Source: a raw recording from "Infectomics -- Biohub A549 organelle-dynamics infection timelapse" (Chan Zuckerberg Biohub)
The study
Live A549 human lung adenocarcinoma cells carrying fluorescent reporters are filmed on Mantis, a combined label-free and light-sheet microscope, to follow organelles and cell state during flavivirus infection. For this marker the record lists Zika virus at MOI 5 (16 fields, well B4) and an uninfected control (4 fields, well A4).

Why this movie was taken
It is one infected field of well B4 from that collection, not chosen for what it shows. Left: fluorescence, green = G3BP1 (cytosolic; gathers in stress granules), magenta = pAL17, a viral infection reporter. From general knowledge, not the record, such sensors are anchored in the endoplasmic reticulum and move into the nucleus once the viral protease cuts them. Right: label-free phase, same field, one plane. 67 frames, 30 min apart, 3 to 36 h after infection (taking the archive's hours as the first frame); virus was added before filming. 0.227 µm per pixel. Fluorescence is a projection that may not span the whole cell depth, at gamma 0.7 and fixed contrast; bright parts can saturate. Bleaching, drift and focus are uncorrected. Fields of one well may overlap.

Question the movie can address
Do the distributions of G3BP1 and the reporter, and the cells' shape and number, change over time, and do cells differ?

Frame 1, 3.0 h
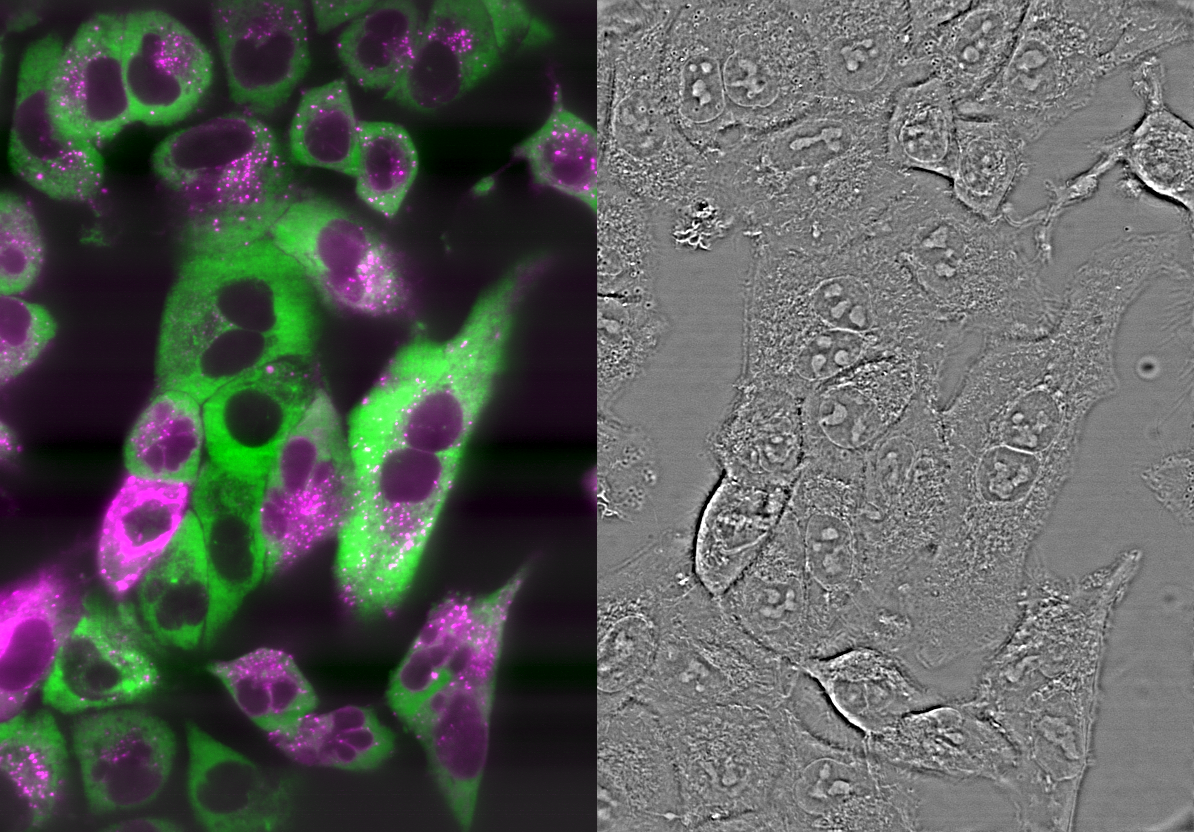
These A549 lung epithelial cells are at the start of a possible Zika infection cycle. Zika is known to translate its RNA genome at the endoplasmic reticulum (ER) and to remodel those membranes for replication. The viral protease cuts the polyprotein there and should also cut the reporter, freeing it to enter the nucleus. G3BP1 is an RNA-binding protein that condenses with stalled mRNAs into stress granules when translation initiation is blocked. Flaviviruses often suppress this response, so the film can ask whether granules form before, after or without reporter relocation.

At 3 h the cells look largely unstressed. They lie flat and spread in touching groups, with clear nucleoli in phase, and several appear to have two or lobed nuclei. G3BP1 is mostly diffuse in the cytosol and excluded from nuclei; one cell has brighter patches beside its nucleus, which alone do not establish stress granules.

Reporter level differs greatly between neighbours, probably through uneven expression. Many cells hold it in puncta beside the nucleus, possibly in vesicles or aggregates. One bright, thick-edged cell shows it around an irregular dark centre without a clear nuclear outline or nucleoli in phase, perhaps condensed chromosomes of a mitotic cell. The weak signal over other nuclei may be baseline leak or out-of-focus light, so it cannot yet be read as infection.

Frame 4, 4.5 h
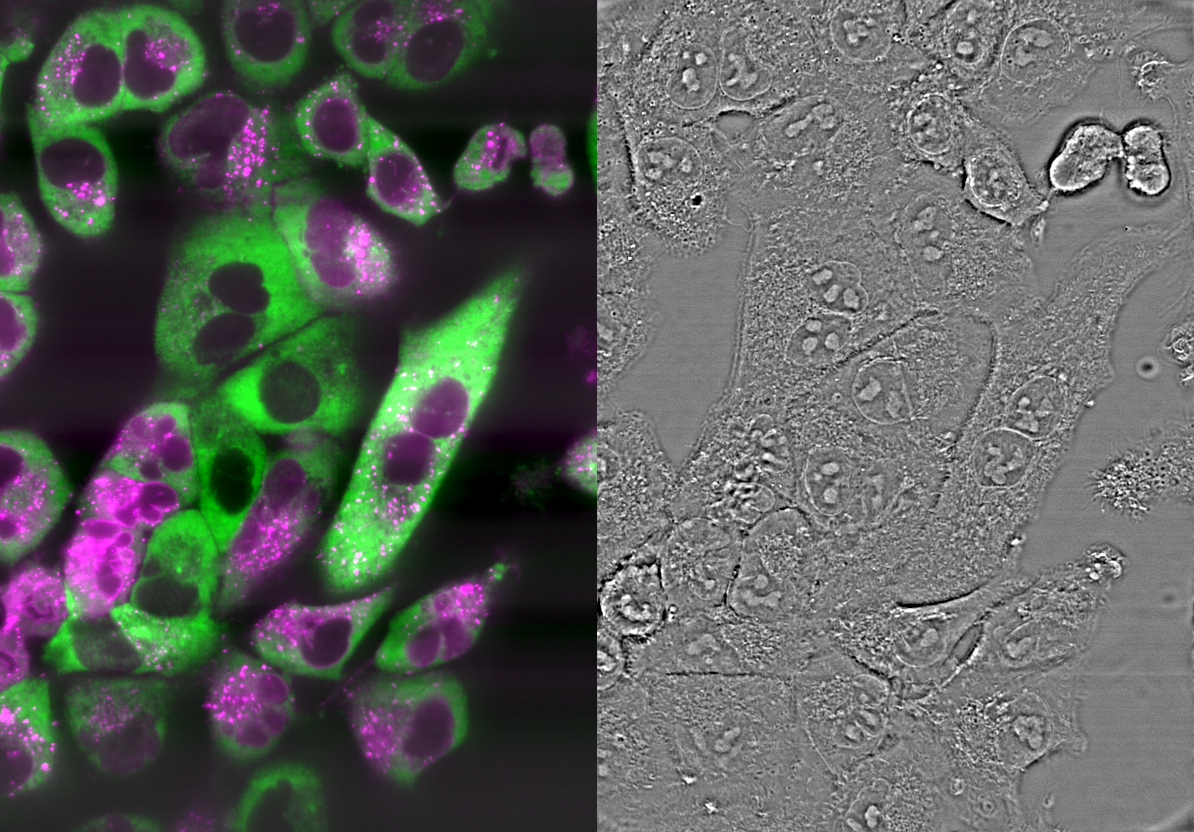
Several cells are dividing, so exposure to virus has not stopped the cell cycle here. The bright reporter cell splits into two daughters by 3.5 h, confirming that its irregular dark centre was condensed chromosomes with reporter-bearing membranes pushed around them. Both daughters spread and rebuild nuclei with several lobes by 4.5 h.

A second cell, near the upper gap, retracts its processes, becomes a sphere at 4.0 h and is two lobes at 4.5 h. The bright cell at the left edge rounds around a dark bar, probably a metaphase plate, and then appears to divide too. Lobed daughter nuclei suggest that some of the lobing seen at 3 h follows mitosis, perhaps uneven chromosome segregation, rather than infection.

Interphase cells show no clear reporter shift into nuclei. G3BP1 stays largely diffuse. The bright spots in the long G3BP1-rich cell overlap reporter puncta, so they are not convincing stress granules.

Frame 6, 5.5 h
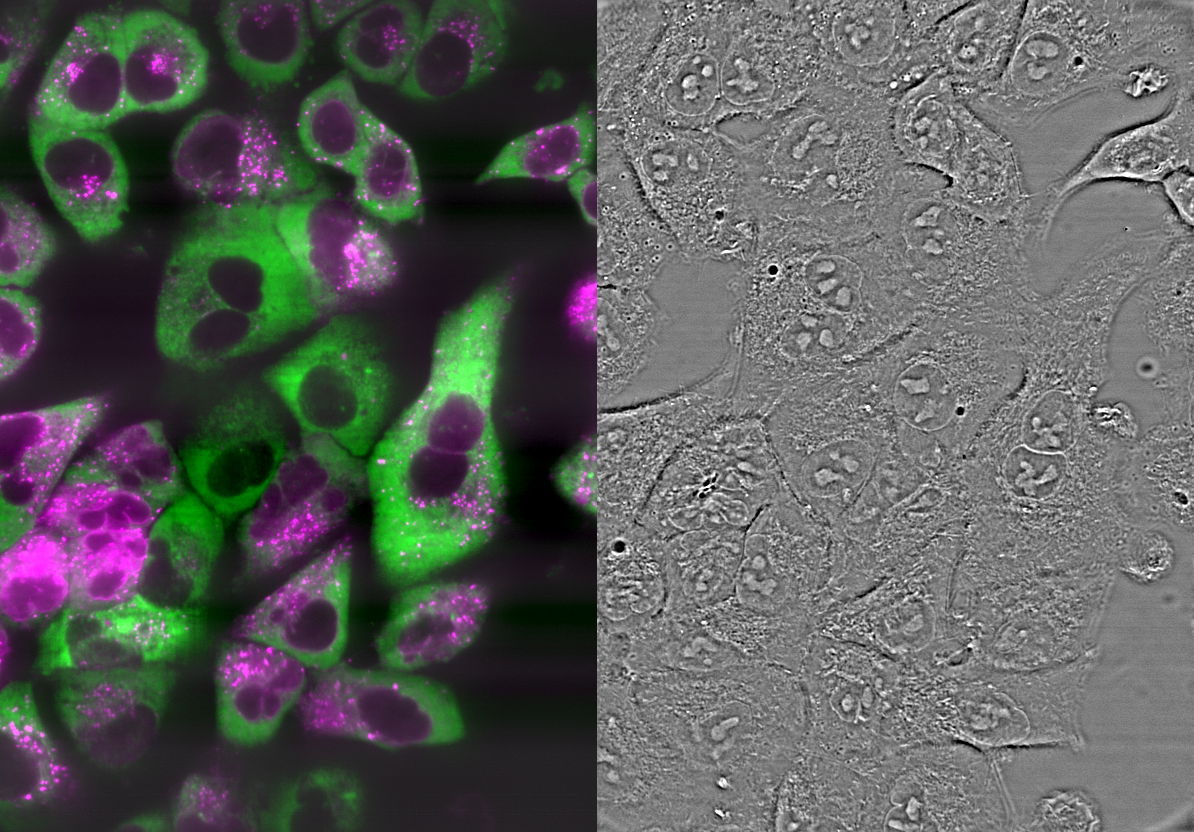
The cells are still finishing mitosis and remodelling their shape, with no clear sign yet of viral protease activity or translational stress. Near the upper gap, the two rounded daughters flatten into tapered cells by 5.0 h, probably by rebuilding adhesions and actin-driven protrusions, and one is leaving the field. At the left, a cell spreads toward the gap beside it, while the long G3BP1-rich cell shortens and broadens.

That cell's G3BP1 looks dimmer as it widens, probably because the cytoplasm is thinner; bleaching could contribute. The G3BP1-rich patch beside a neighbour's nucleus also evens out as that cell changes shape, which favours thicker cytoplasm over a stress granule.

Reporter outlines the clefts between nuclear lobes in the earlier daughters, as expected for uncut protein in ER and nuclear envelope. The left-edge cell that rounded earlier now looks much brighter, but its nuclear lobes remain darker than its cytoplasm, so brightness alone does not indicate cleavage.

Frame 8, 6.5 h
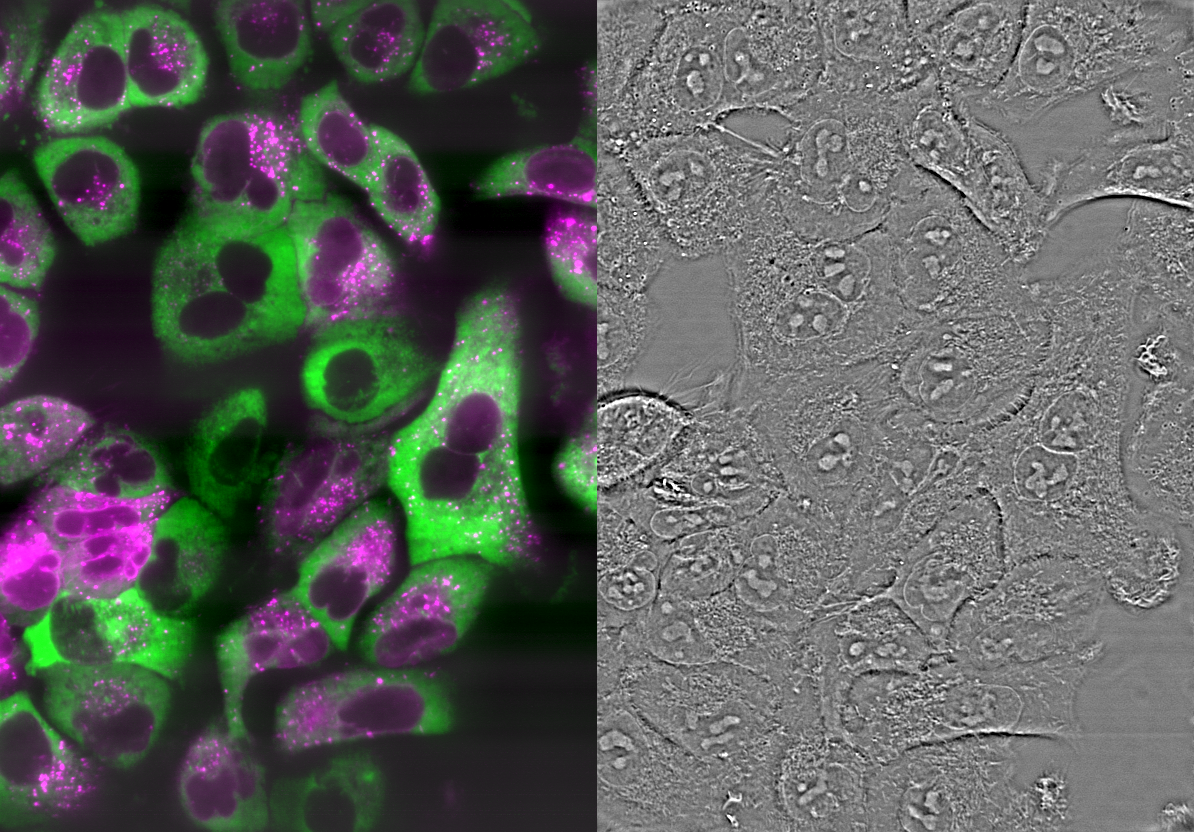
Another cell seems to be preparing to divide, while its neighbours keep crawling and reshaping without clear viral or stress signals. The cell that spread toward the left-hand gap starts to draw in by 6.0 h and is a thick, smooth-edged oval by 6.5 h. Its nuclear outline is hard to make out, and reporter and G3BP1 extend across much of the cell. This fits mitotic rounding with nuclear envelope breakdown, so mixing of the two markers here should not be read as protease cleavage. Detachment is the alternative, and whether daughters appear will decide it.

In the G3BP1-rich cell with two nuclei, the upper process shortens further and reporter puncta scatter through the cytoplasm, perhaps carried along microtubules. The neighbour beside it rounds up and gathers G3BP1 in a smooth crescent next to its nucleus, more like thicker cytoplasm than stress granules. Interphase nuclei still exclude G3BP1 and gain no obvious reporter.

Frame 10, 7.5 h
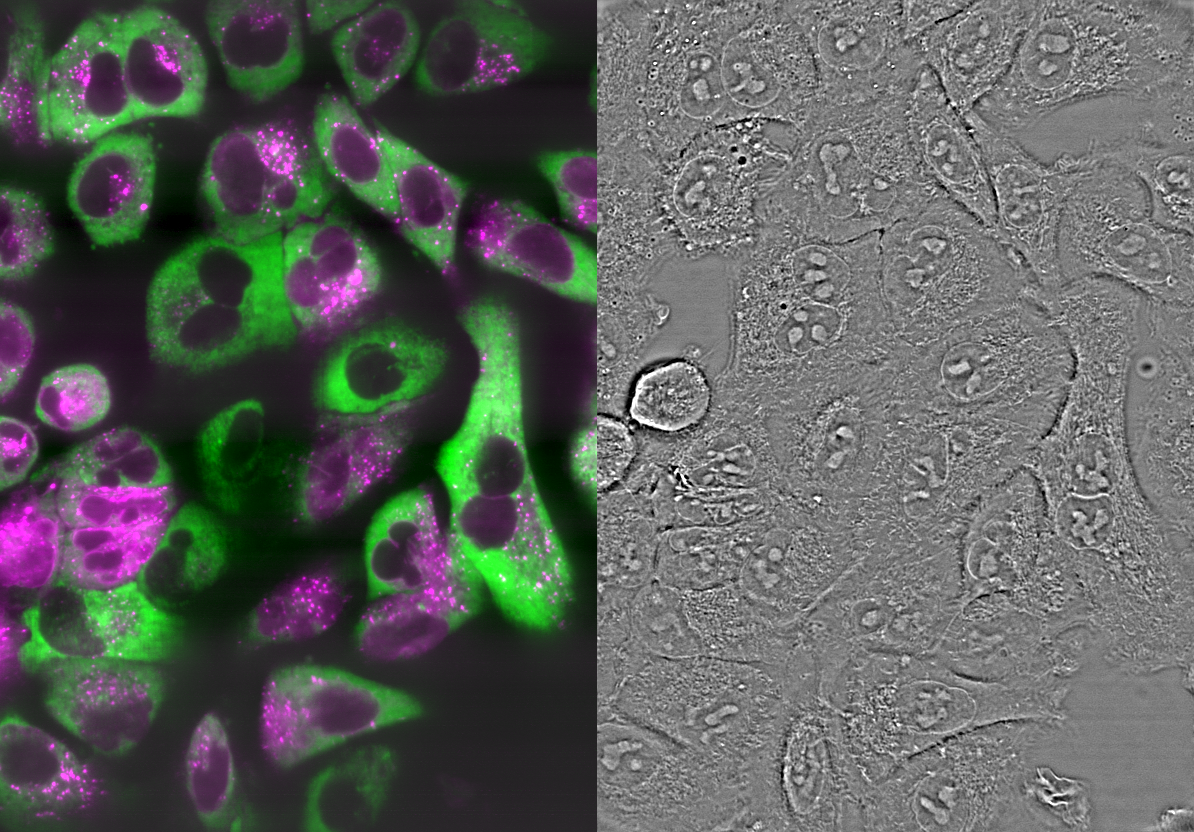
The cell beside the left-hand gap was indeed dividing. It is still a thick rounded body at 7.0 h, and by 7.5 h two small, tightly rounded cells lie next to each other, so detachment is now unlikely. The daughter in full view already has a small dark nucleus pushed to one side, with reporter and G3BP1 excluded from it, as expected when the envelope reseals. The mixing at 6.5 h was therefore probably envelope breakdown rather than protease cleavage.

The G3BP1-rich cell with two nuclei re-elongates and pushes its broad lower end toward free space. Its nuclei shift the same way and its reporter puncta now crowd beside and ahead of them, probably carried by actin-driven protrusion and microtubule transport. G3BP1 stays smooth there. Near the bottom, another cell narrows into a thick-edged spindle but keeps a distinct nucleus, so it could be retracting or starting to round.

Interphase nuclei gain no clear reporter, and no convincing stress granules appear.

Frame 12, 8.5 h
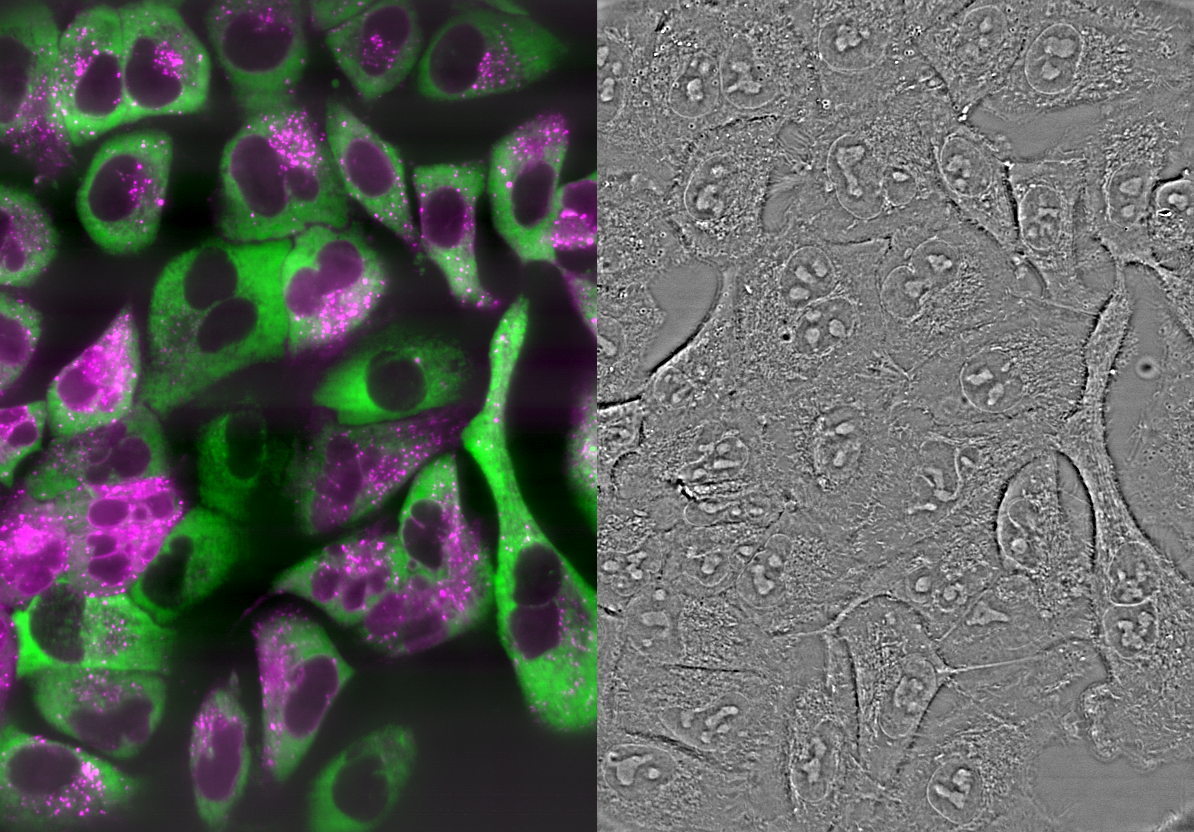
The cells are still busy with motility and recovery from division, with no clear viral or stress signal yet. The G3BP1-rich cell with two nuclei now migrates directionally: its broad front ruffles into the lower gap, both nuclei follow, and its rear thins into a long tail by 8.5 h. This fits actin-driven protrusion at the front while myosin contraction draws in the body and rear adhesions release late. Its bright spots still overlap reporter puncta, so they are not good stress-granule candidates.

The fully visible daughter beside the left-hand gap is oval at 8.0 h and flat and tapered by 8.5 h, with reporter strong in its cytoplasm but lower in its nucleus. Below, a cell trades its long process for a new orientation, leaving thin strands probably still attached to the substrate or neighbours. The nearby spindle-shaped cell keeps its nucleus and has not rounded, favouring retraction over mitotic entry.

A spreading cell at the centre shows several separate nuclear lobes, perhaps from an earlier faulty division.

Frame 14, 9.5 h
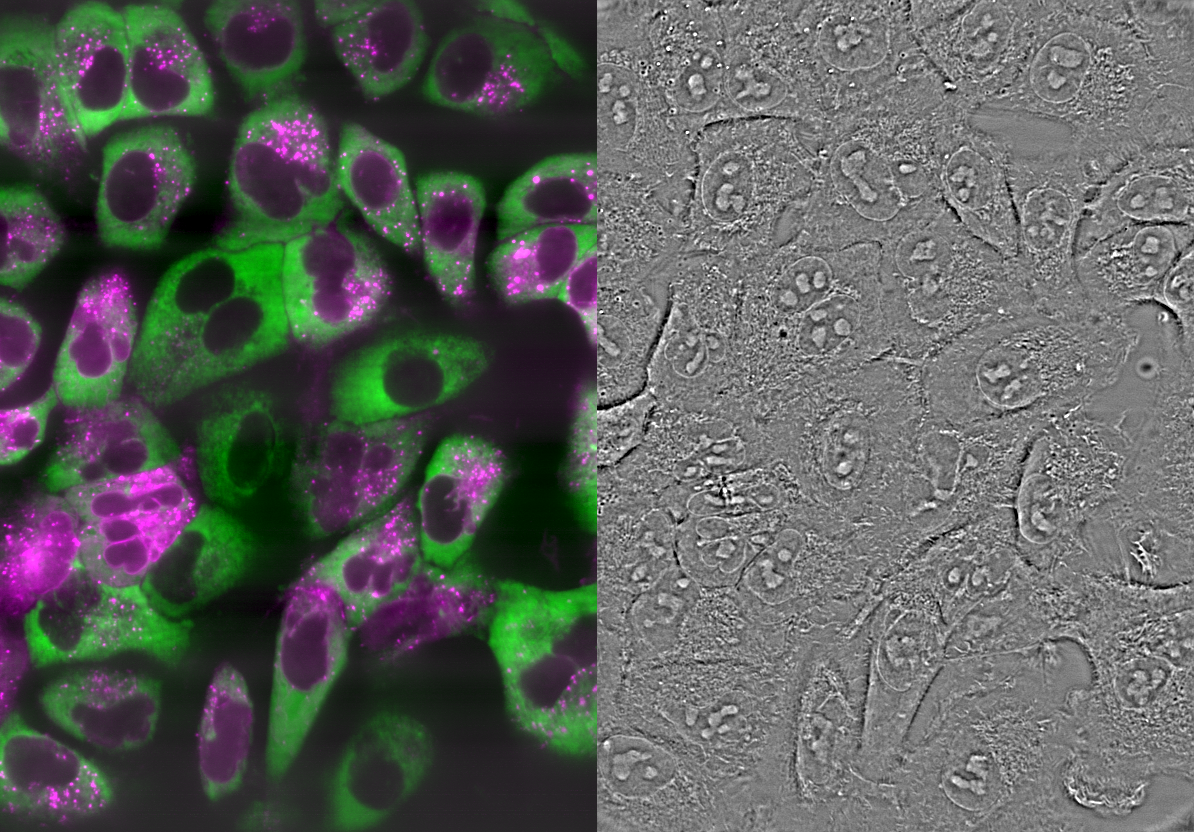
The long G3BP1-rich cell completes its migration step by releasing its rear. The tail present at 8.5 h is gone by 9.0 h, leaving a short point and fine strands, probably retraction fibres still stuck to the substrate. The pull-back takes at most 30 min, much faster than the tail's slow drawing-out, as expected when myosin tension overcomes the last adhesions. By 9.5 h the cell is broad and touches the neighbour beside it.

Neighbours respond to the space it left. The cell with a cleft nucleus turns from a pointed to a broad shape and gathers its reporter puncta on the freed side. Reporter strands lie in its nuclear cleft, probably envelope folds rather than freed reporter. Lower down, another cell stretches into a wedge, with its nucleus and puncta at the end meeting the many-lobed cell.

G3BP1 stays smooth. The faint reporter over nuclei in G3BP1-poor cells was already there at 8.5 h, so it does not indicate new cleavage.

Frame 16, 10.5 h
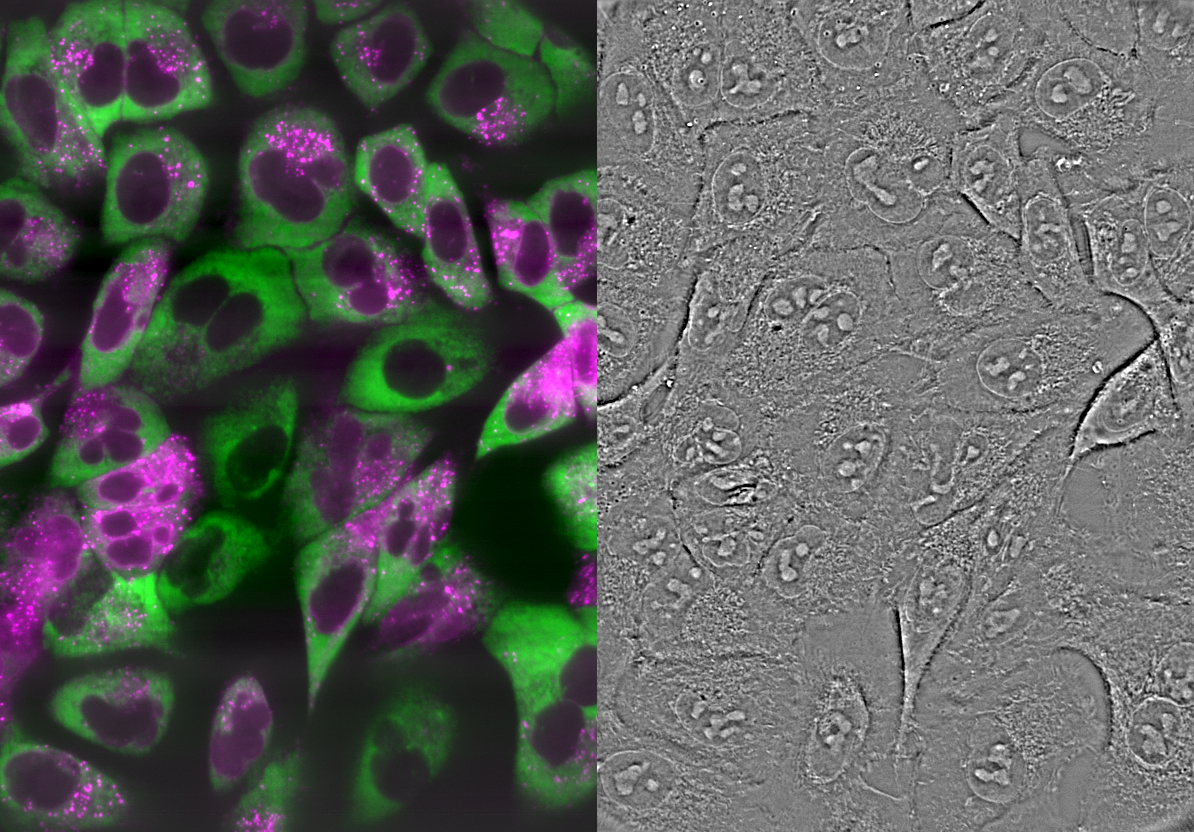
The cell with the cleft nucleus breaks away and crosses the gap, the fastest migration so far. It is broad at 9.5 h, a narrow spindle by 10.0 h, and by 10.5 h a wedge touching the cells at the right edge, more than its own length from where it began. Its reporter-rich side, already facing free space, becomes the front, while the nucleus and G3BP1-rich cytoplasm trail. This probably reflects actin-driven protrusion and myosin-driven rear contraction, with ER and vesicles ahead of the nucleus.

Reporter brightens sharply at that front while the deeply folded nucleus stays dark, so crowding of membranes into a thick, narrow cell explains it better than cleavage. The many-lobed cell below stretches into the vacated space, and the wedge-shaped cell beside it tapers to a thin tail, perhaps because released contact frees them to move.

G3BP1 crescents beside other nuclei remain smooth, without convincing stress granules, and no nuclei clearly gain reporter.

